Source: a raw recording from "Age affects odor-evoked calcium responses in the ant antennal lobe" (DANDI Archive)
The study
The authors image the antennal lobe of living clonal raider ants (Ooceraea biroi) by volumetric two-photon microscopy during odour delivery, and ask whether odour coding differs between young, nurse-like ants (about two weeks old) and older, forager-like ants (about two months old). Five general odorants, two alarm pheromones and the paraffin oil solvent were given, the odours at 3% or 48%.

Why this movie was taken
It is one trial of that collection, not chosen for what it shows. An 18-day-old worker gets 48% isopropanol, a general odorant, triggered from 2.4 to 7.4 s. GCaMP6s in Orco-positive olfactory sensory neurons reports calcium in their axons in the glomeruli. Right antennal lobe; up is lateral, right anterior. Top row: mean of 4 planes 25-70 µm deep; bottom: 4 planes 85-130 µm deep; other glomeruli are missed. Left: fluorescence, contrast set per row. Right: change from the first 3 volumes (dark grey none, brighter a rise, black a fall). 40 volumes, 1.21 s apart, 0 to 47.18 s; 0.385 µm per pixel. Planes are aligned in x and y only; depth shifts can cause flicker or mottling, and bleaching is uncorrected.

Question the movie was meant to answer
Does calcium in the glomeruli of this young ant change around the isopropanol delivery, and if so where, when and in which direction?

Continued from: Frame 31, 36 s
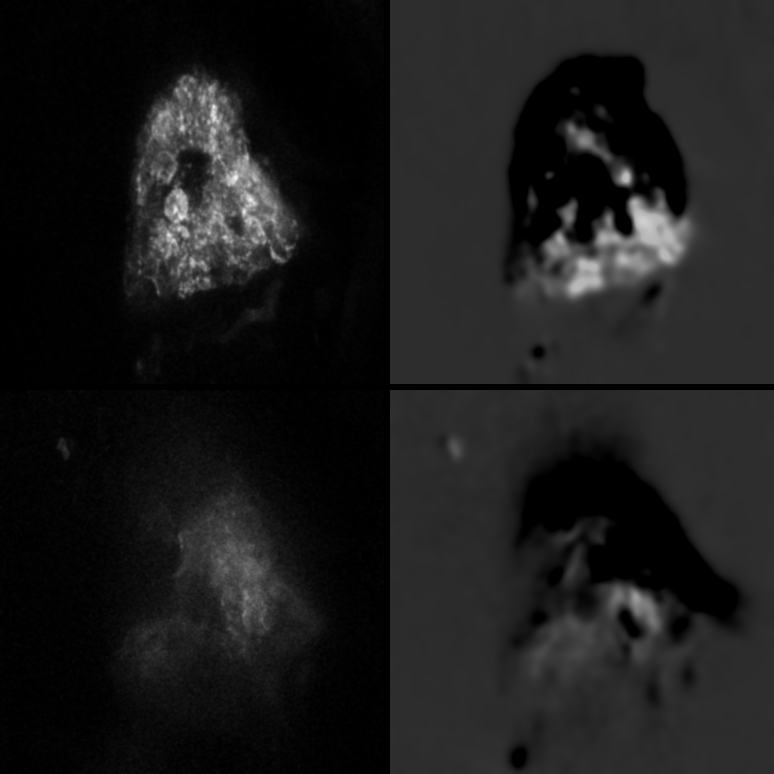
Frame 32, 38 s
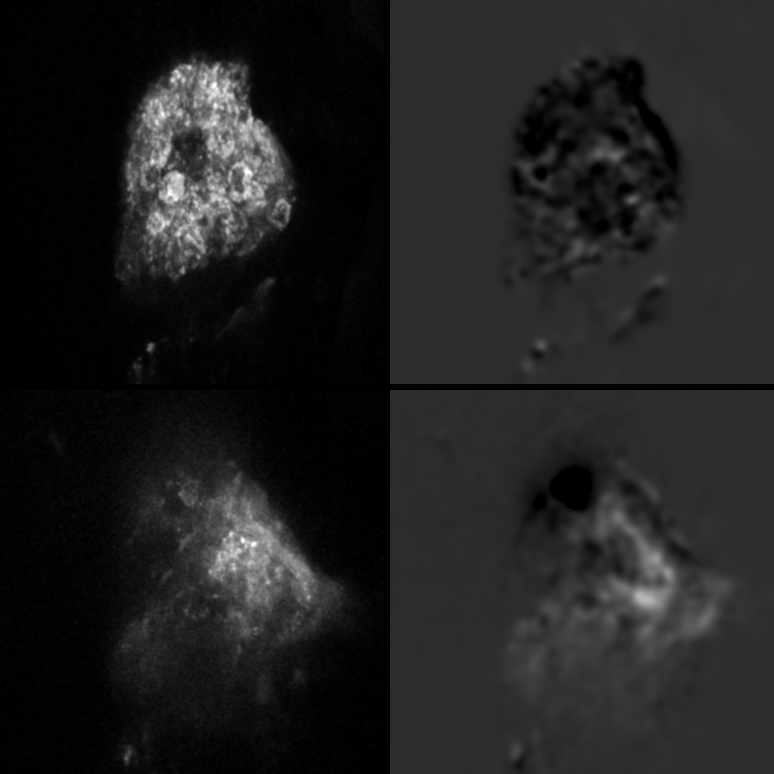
The brain has probably settled most of the way back within one volume, and the deep sensory terminals still show a raised GCaMP6s signal about 30 s after valve closure. The ringed superficial glomeruli, the deep axon band and the central granular glomerulus have all reappeared, and the strong medial rises and lateral falls in the superficial planes have gone, so those were displacement rather than recruitment or inhibition.

The same band runs along the anterior side of the central glomerulus and is strongest at the medial core, which supports lasting calcium there, probably from residual isopropanol or a slow receptor. The central glomerulus itself is back at its resting level.

The round lateral fall has deepened to about 40% below rest. It covers the lateral glomerulus, whose dim ring is again in its old place, so the early responder probably has returned past rest into an undershoot. The larger step since 35 s follows a big shift, so some of the extra depth is probably offset. The anterior-medial rise near the axon band and the superficial mottling probably also include this offset.

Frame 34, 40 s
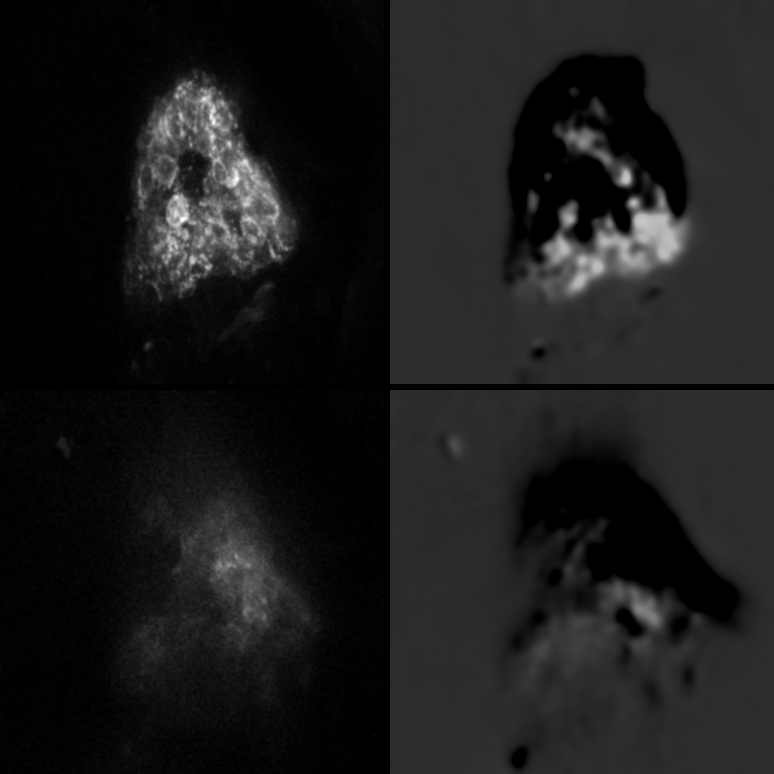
The deep sensory terminals hold their raised GCaMP6s signal for one more volume, about 31 s after valve closure, before the brain probably shifts again at 40 s. At 39 s the band anterior to the central granular glomerulus and the medial core keep their pattern. The anterior-medial rise beside the axon band weakens within that volume, supporting the view that it was depth offset, while the core's persistence still favours lasting calcium. The lateral glomerulus is sharply ringed at 39 s and still nearly 40% below rest, so its low signal does not depend on poor alignment alone; its terminals have probably lost calcium relative to the time before the odour.

At 40 s the axon band and central granular glomerulus are lost, and the superficial lobe narrows as its bright glomerulus moves medially. Strong medial rises facing lateral falls repeat the 36 s pattern, so this is displacement, not recruitment with inhibition. A patch near the medial core remains raised, but its calcium cannot be measured here.

Shifts now recur every few seconds, long after the odour pulse, suggesting spontaneous movement by the ant.

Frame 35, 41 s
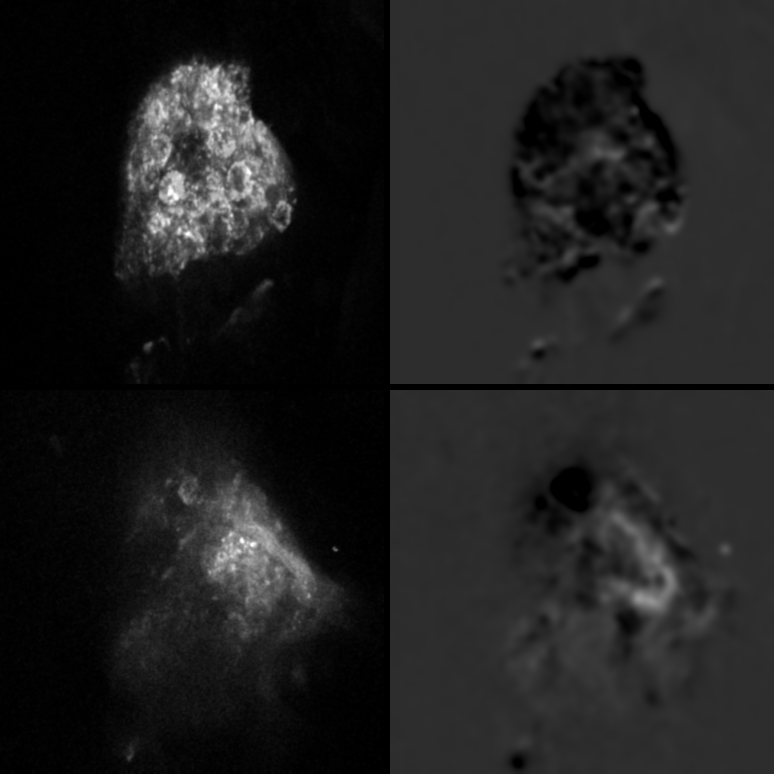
The brain has probably settled most of the way back within one volume, and some deep sensory terminals still show a raised GCaMP6s signal about 34 s after valve closure. The axon band, the central granular glomerulus and the ringed superficial glomeruli have reappeared, while the strong medial superficial rises have gone, confirming that the 40 s pattern was displacement.

The raised signal is now a narrow hook, running along the inner side of the axon band and ending at the medial core. The core's return after yet another shift favours lasting calcium, probably from residual isopropanol or a slow receptor. The arm beside the axon band is less secure, because falls line the band's outer edge as they would after a small displacement.

The round lateral fall lies directly over the ringed lateral glomerulus, still about a third below rest. The terminals that answered first and recovered first are therefore also the clearest case of calcium below the pre-odour level. Mottled superficial falls remain as ambiguous as before.

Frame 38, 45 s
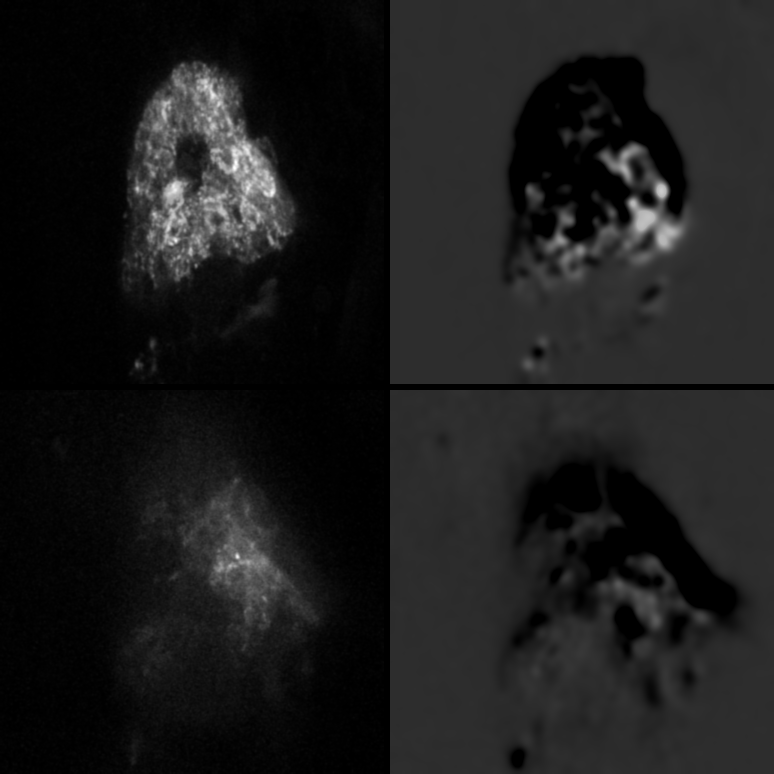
The deep sensory terminals appear to lose more of their raised calcium up to 44 s, about 36 s after valve closure, before the brain probably shifts again at 45 s. The axon band and central granular glomerulus stay recognisable through 44 s, while the hook beside the band weakens and breaks up and the medial core dims and shrinks. That fits slow recovery as residual isopropanol clears, but a fall just medial to the core deepens at the same time, so a changing depth offset may account for part of the loss.

In the superficial planes, a glomerulus-sized medial fall sharpens and persists; lowered calcium is possible, but so is displaced tissue.

At 45 s the axon band and central glomerulus fade together and the superficial lobe narrows. Its strong anterior-medial rises, facing broad lateral and anterior falls, are displacement rather than new recruitment with inhibition. Some signal remains near the medial core, but this volume cannot show whether recovery is complete.

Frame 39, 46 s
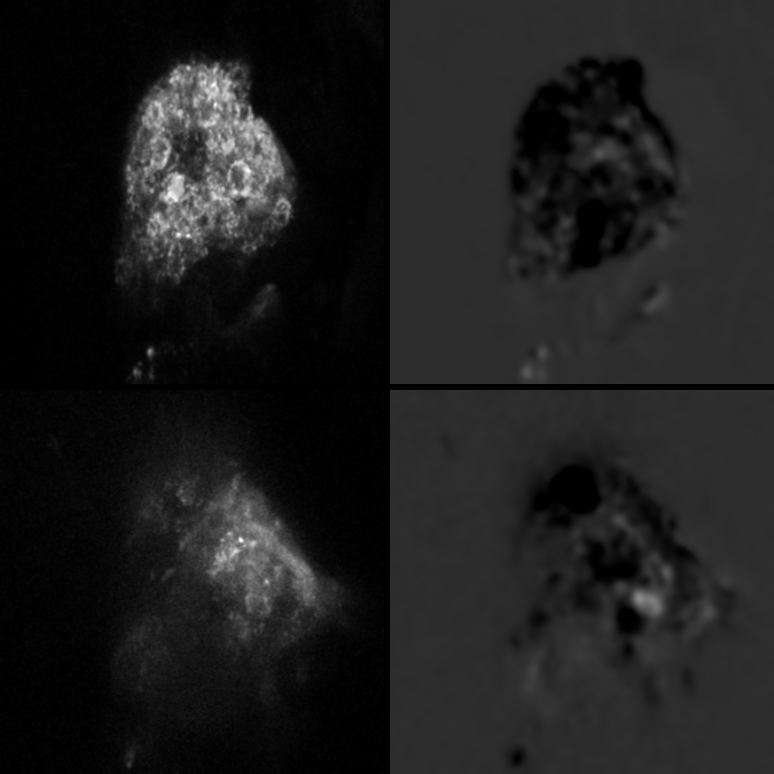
The brain has probably settled most of the way back within one volume, leaving a compact group of deep sensory terminals as the clearest remaining rise in GCaMP6s signal nearly 39 s after valve closure. The axon band, central granular glomerulus and ringed superficial glomeruli have reappeared, while the strong anterior-medial superficial rises have gone, so the 45 s pattern was displacement.

The medial core's return fits lasting calcium, but a sharp fall lies directly against it, so offset may shape this small rise. Only faint traces of the strip along the anterior side of the central glomerulus remain, and the lateral territory is back near rest, so recovery there is likely. The new falls within the central glomerulus follow directly on the shift and are too uncertain to indicate inhibition.

The lateral glomerulus shows only as a faint ring, about half its resting brightness. Its signal was already a third below rest before this shift, so an undershoot is likely, but offset probably exaggerates it in this volume. A glomerulus-sized medial fall in the superficial planes has also returned; lowered calcium or displaced tissue could explain it.

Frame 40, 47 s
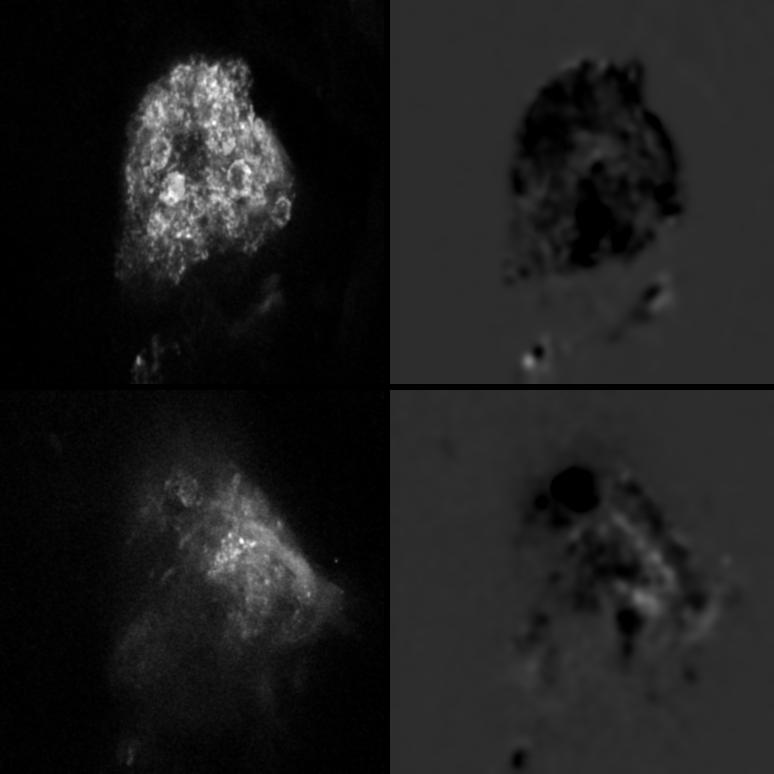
The deep sensory terminals end the trial close to rest in most places, but not uniformly, about 40 s after valve closure. The medial core keeps a weak GCaMP6s rise of about a fifth that has lost its compact shape, and a thin rise along the inner side of the axon band rebuilds the hook seen at 41 s. Terminals could fire again, but a small change in sampled depth is likelier, because the hook's return comes with falls along the band's outer edge. The lateral territory is back at its resting level.

The lateral glomerulus is clearer than a volume ago and remains about 40% below rest, with the round fall lying on its ring. That is far deeper than the average superficial dimming of about 15%, so bleaching alone does not explain it; a lasting undershoot in the first responder is likely.

The medial superficial fall widens and the anterior margin darkens. Bleaching, displaced tissue or lowered calcium could each contribute, so inhibition there stays unproven.

Overall, isopropanol raised calcium strongly in many deep terminals and modestly in superficial ones, building from about 5 s. The superficial rise peaked near 8 s, the deep one between 10 and 15 s, after valve closure, and it faded slowly and unevenly while the earliest glomerulus dropped below rest.

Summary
Olfactory sensory neurons carry odour signals from the antenna to glomeruli. Depolarisation through Orco-containing receptors produces spikes, and calcium enters their axon terminals, where GCaMP6s reports it. The lobe was at rest until about 2 s. At 4 s the brain probably shifted, hiding any earliest response. At 5 s the lateral granular glomerulus led the response, with weaker rises around it, and by 7 s several deep areas had joined. The deep response grew after odour delivery ended at 7.4 s, becoming a broad field that held from about 10 to 15 s. The central granular glomerulus rose by about 40%, far less than its neighbours. Superficial terminals rose modestly, by about 14% on average at 8 s, and lost this rise by about 17 s. Recovery was uneven: the lateral glomerulus declined from 10 s and fell below rest from 19 s, while by 24 s the strongest remaining signal lay in the lateral territory and a medial core. Shifts at 27, 33, 36, 40 and 45 s moved tissue out of the sampled planes, with partial returns between them. At 47 s most deep terminals were near rest, with a weak rise left in the core and the lateral glomerulus about 40% below rest.

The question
The movie answers most of it. Calcium very probably rises around isopropanol delivery: first in the lateral glomerulus at 5 s, across several deep areas and more weakly in lateral and medial superficial glomeruli by 7 s, and most broadly in the deep lobe from 10 to about 15 s. The decline from 15 to 25 s is readable, and it includes one probable decrease: the lateral glomerulus goes below its pre-odour level while its ring stays in place. The 8 s frame is the clearest evidence, because the anatomy is well aligned and both levels respond. Another isopropanol trial of this ant, still at this stage, shows a closely similar superficial pattern. Exact onset, the late superficial falls and the core's final recovery remain uncertain, and the frames at 4, 27, 33, 36, 40 and 45 s are dominated by displacement. Without the solvent control, isopropanol cannot be separated from air-pulse effects.

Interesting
1. The central granular glomerulus brightens less than its surroundings. It starts bright, and some of its gain may be neighbours' light, so the movie does not show whether it responds weakly or not at all. In two other trials of this ant, with isopropanol and ethanol, the same area brightens strongly, which argues against an insensitive receptor. I am fairly sure that it is not silent to these odours. Test with a concentration series and thinner optical sections.

2. Deep calcium builds after the valve closes and persists beyond 20 s. Residual odour, prolonged receptor activity or slow calcium clearance could explain this; in flies, sensory neurons fire on for seconds after strong pulses, from a cause still unsettled (PMC4994068). I am confident of the persistence to 31 s, less so later. Measure odour with a photoionisation detector while recording sensilla, and vary the dose.

3. The first glomerulus to respond is also the first to recover, and then stays below rest. Its ring remains visible in every aligned volume, and the same late fall follows in the two other trials, one of them without any shift, so displacement is not the main cause. Its neurons may pause after strong firing, or interneurons may inhibit their terminals. I am fairly confident of the fall, less of its size late on. Test with GABA-receptor blockers, sensillum recordings and a calcium-independent marker.

